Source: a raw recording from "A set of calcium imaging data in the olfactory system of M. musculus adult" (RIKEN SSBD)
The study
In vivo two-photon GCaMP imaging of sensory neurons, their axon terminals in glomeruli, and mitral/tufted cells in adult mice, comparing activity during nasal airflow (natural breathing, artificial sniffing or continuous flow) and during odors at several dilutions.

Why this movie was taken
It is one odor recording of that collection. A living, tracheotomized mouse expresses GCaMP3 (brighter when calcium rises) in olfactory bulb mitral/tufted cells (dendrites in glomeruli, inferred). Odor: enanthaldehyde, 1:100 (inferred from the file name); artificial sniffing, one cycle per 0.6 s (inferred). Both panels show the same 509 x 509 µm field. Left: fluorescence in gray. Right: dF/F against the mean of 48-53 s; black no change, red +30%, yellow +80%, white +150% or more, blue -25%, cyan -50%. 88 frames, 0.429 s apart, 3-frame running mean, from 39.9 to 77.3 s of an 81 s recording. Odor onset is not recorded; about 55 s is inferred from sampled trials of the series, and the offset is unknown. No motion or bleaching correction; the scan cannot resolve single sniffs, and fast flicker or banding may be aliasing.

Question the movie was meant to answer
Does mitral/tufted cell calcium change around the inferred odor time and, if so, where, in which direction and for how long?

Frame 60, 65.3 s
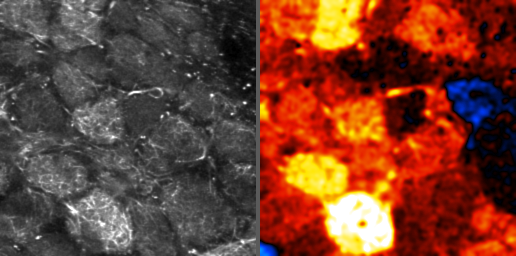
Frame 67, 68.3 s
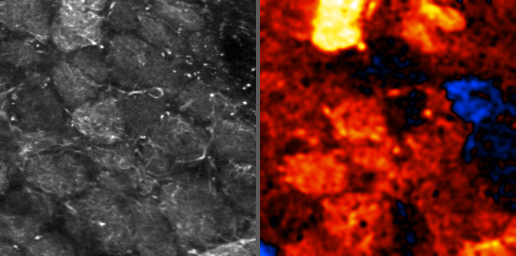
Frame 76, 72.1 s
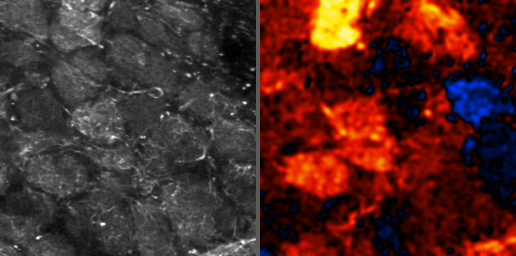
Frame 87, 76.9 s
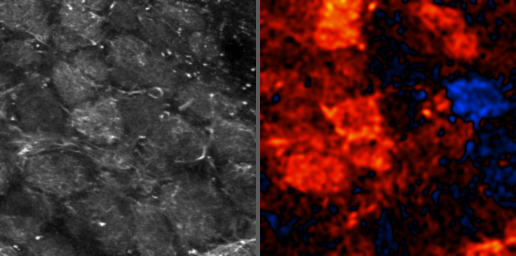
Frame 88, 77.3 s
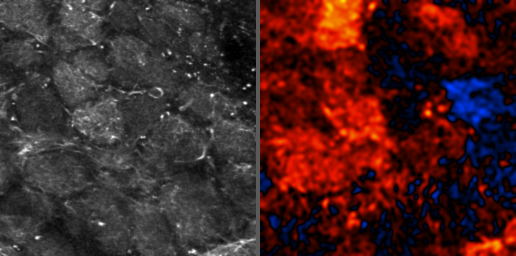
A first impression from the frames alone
One glomerulus gains calcium when others lose it near 67 s, then outlasts them and declines in two phases. Seen: between about 67.0 and 68.3 s this glomerulus rises (notes: about +77% to +110%) while the lower-left-centre glomerulus drops steeply. It stays high to about 74 s, then declines faster. The notes report the same step in a second recording of the field. Inference: release from lateral inhibition, receptors that respond to falling concentration (relief from receptor antagonism or depolarization block of the sensory neurons at high dose), or lingering odorant. GCaMP3 decay alone cannot produce a rise, and a slow-then-fast fall is not a single exponential. Relief from overload at 1:100 would be a peripheral origin and would predict the rise in sensory terminals too.

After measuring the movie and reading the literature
One glomerulus brightens when the odor apparently stops
About 12 seconds after a smell response began in one mouse, 9 of 18 measured spots in the olfactory bulb faded while 2 brightened, and the stronger of these stayed active for about 8 seconds; the same happened in a repeat, but the cause was not tested.

The cause of this event was not tested: there is no odor trace, dilution series, clean-air trial or sensory-terminal movie among the files. What is seen is firm but small: one field, one odor and dose, two trials.

Mitral/tufted calcium rises in many glomeruli at about 55 s. Twelve seconds later the field splits: of 18 measured regions, 9 fall in both trials, 2 rise in both and 7 do neither consistently. The lower-left-centre glomerulus drops from about +200% to +30%, while in the same frame the upper-edge one rises from +122% to +159%, 32 times its baseline noise, after ten seconds of decline. The repeat gives 36 times noise, and the step maps correlate at 0.98. Motion is at most 0.2 pixel in the main movie and a neighbour on the same scan lines falls, which argues against motion, focus and detector effects. The three-frame averaging smears the step but cannot create a rise from a decaying signal. Averaging and the line scan do hide any order within about 0.4 s. The later decline accelerates; two distinct phases are not established.

The simultaneous drop implies that delivery stopped or fell near 67 s (inference). Indicator decay alone does not explain the persistence, since the other glomerulus falls within seconds. The upper glomerulus keeps a ripple at the frequency expected from aliased sniffs, near the same phase, in both trials. This suggests that inhalation still drives it, perhaps with residual odorant, and the rise would then mean that it responds more to less odor. But such ripple follows the step in both trials in only 3 of 18 regions, and one of those, with a few others, shows it before odor, so airflow or pulsation could contribute. The second riser lacks clear ripple in the main movie.

A glomerulus that had flared and collapsed during odor, with nearby fibers, rises again at 75-77 s as the upper one fades. This fits glomeruli leaving overload in turn, but equally serial release from inhibition. Regions below or near baseline do not rebound, which speaks against general release but not against selective inhibition, and strong lateral inhibition is sparse. Valve-related airflow is not excluded.

The nearest paper I opened, PMC11908152, finds that nearly half of mitral/tufted glomeruli lose response at high concentration; another reports OFF responses in 2% of 91 glomerular regions. What is left is an already excited glomerulus stepping up at apparent offset. The probable source paper could not be opened. I judge it a new case of a known kind, mechanism open.

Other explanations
Release from inhibition as LLC and the oval glomerulus shut off (about 25%). For: steps start in the same frame; local and interglomerular inhibition are proposed to make output non-monotonic. Against: only 2 of 18 regions rise; the glomerulus below baseline and the right-hand one do not recover (-0.02 to -0.03); rising pixels are commonest beyond 320 µm from LLC (10-28%, against 2-8% nearer). Neither excludes selective, sparse inhibition. It still needs drive to keep U active for 8 s.

Airflow or pressure change at valve switching (about 15%). For: off-responses to vacuum are mechanosensory in lateral-bulb sensory terminals; some regions show sniff-rate ripple before odor. Against: U itself shows little before odor (0.3-0.5%). No clean-air trial to exclude it.

Receptors excited by falling concentration or relieved of antagonism (about 5%). For: sign and timing. Against: one nominal odorant; U was strongly excited at onset.

Second odor pulse or surge (about 3%). Against: 9 of 18 regions fall at once.

Focus, motion, detector or averaging artefact (<2%). Against: small shift, opposite signs on the same scan lines, 0.98 repeat.

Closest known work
Nearest: PMC11908152 (passages read): mitral/tufted glomeruli in awake mice; nearly half rise then fall as concentration increases, more so the sensitive ones, attributed to inhibition. Same cells and the property proposed here. Differs: steady steps across concentrations; the passages read show no offset rebound. Left as new: an already excited glomerulus stepping up as others drop at the apparent end of odor, seen in 2 trials of one field.

PMC3578271 (passages read): in vivo mouse bulb; 2% of 91 responding glomerular regions and 3% of juxtaglomerular responders had OFF responses. Differs: U is already strongly ON; mainly juxtaglomerular cells.

PMC6768483 (passages read): responses after odor removal in lateral sensory terminals, investigated as vacuum or pressure effects; none in the dorsal bulb. Supports the airflow rival.

PMC6367436 (passages read): strong lateral inhibition is scarce (about 5% of surrounding glomeruli).

PMC7335155 (passages read): antagonism in odor mixtures; no offset case found.

PMC4585128 (abstract only): habituation after 30 s of odor reflects reduced peripheral input; no rise described.

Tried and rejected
Motion, repeated frames and saturation: rejected; focus argued against by sharp, opposite changes. Spillover from neighbours: rejected, the adjacent area is flat or falling. Averaging: a simulated 3-frame mean of a steadily decaying signal never rises (largest frame-to-frame change -0.005); it only smears a step over 3 frames. Scan aliasing as the cause of the rise: no comparable gain between 58 and 66 s; a further check of this in a check was cut off and gave no usable numbers. Ripple as proof of residual odor: withdrawn. LLC's loss of ripple as evidence: withdrawn. Strict two-phase decline: not established. Dark upper-right area as background control: rejected, baseline too near zero. Searches for the source paper and for depolarization-block rebound gave no direct match.

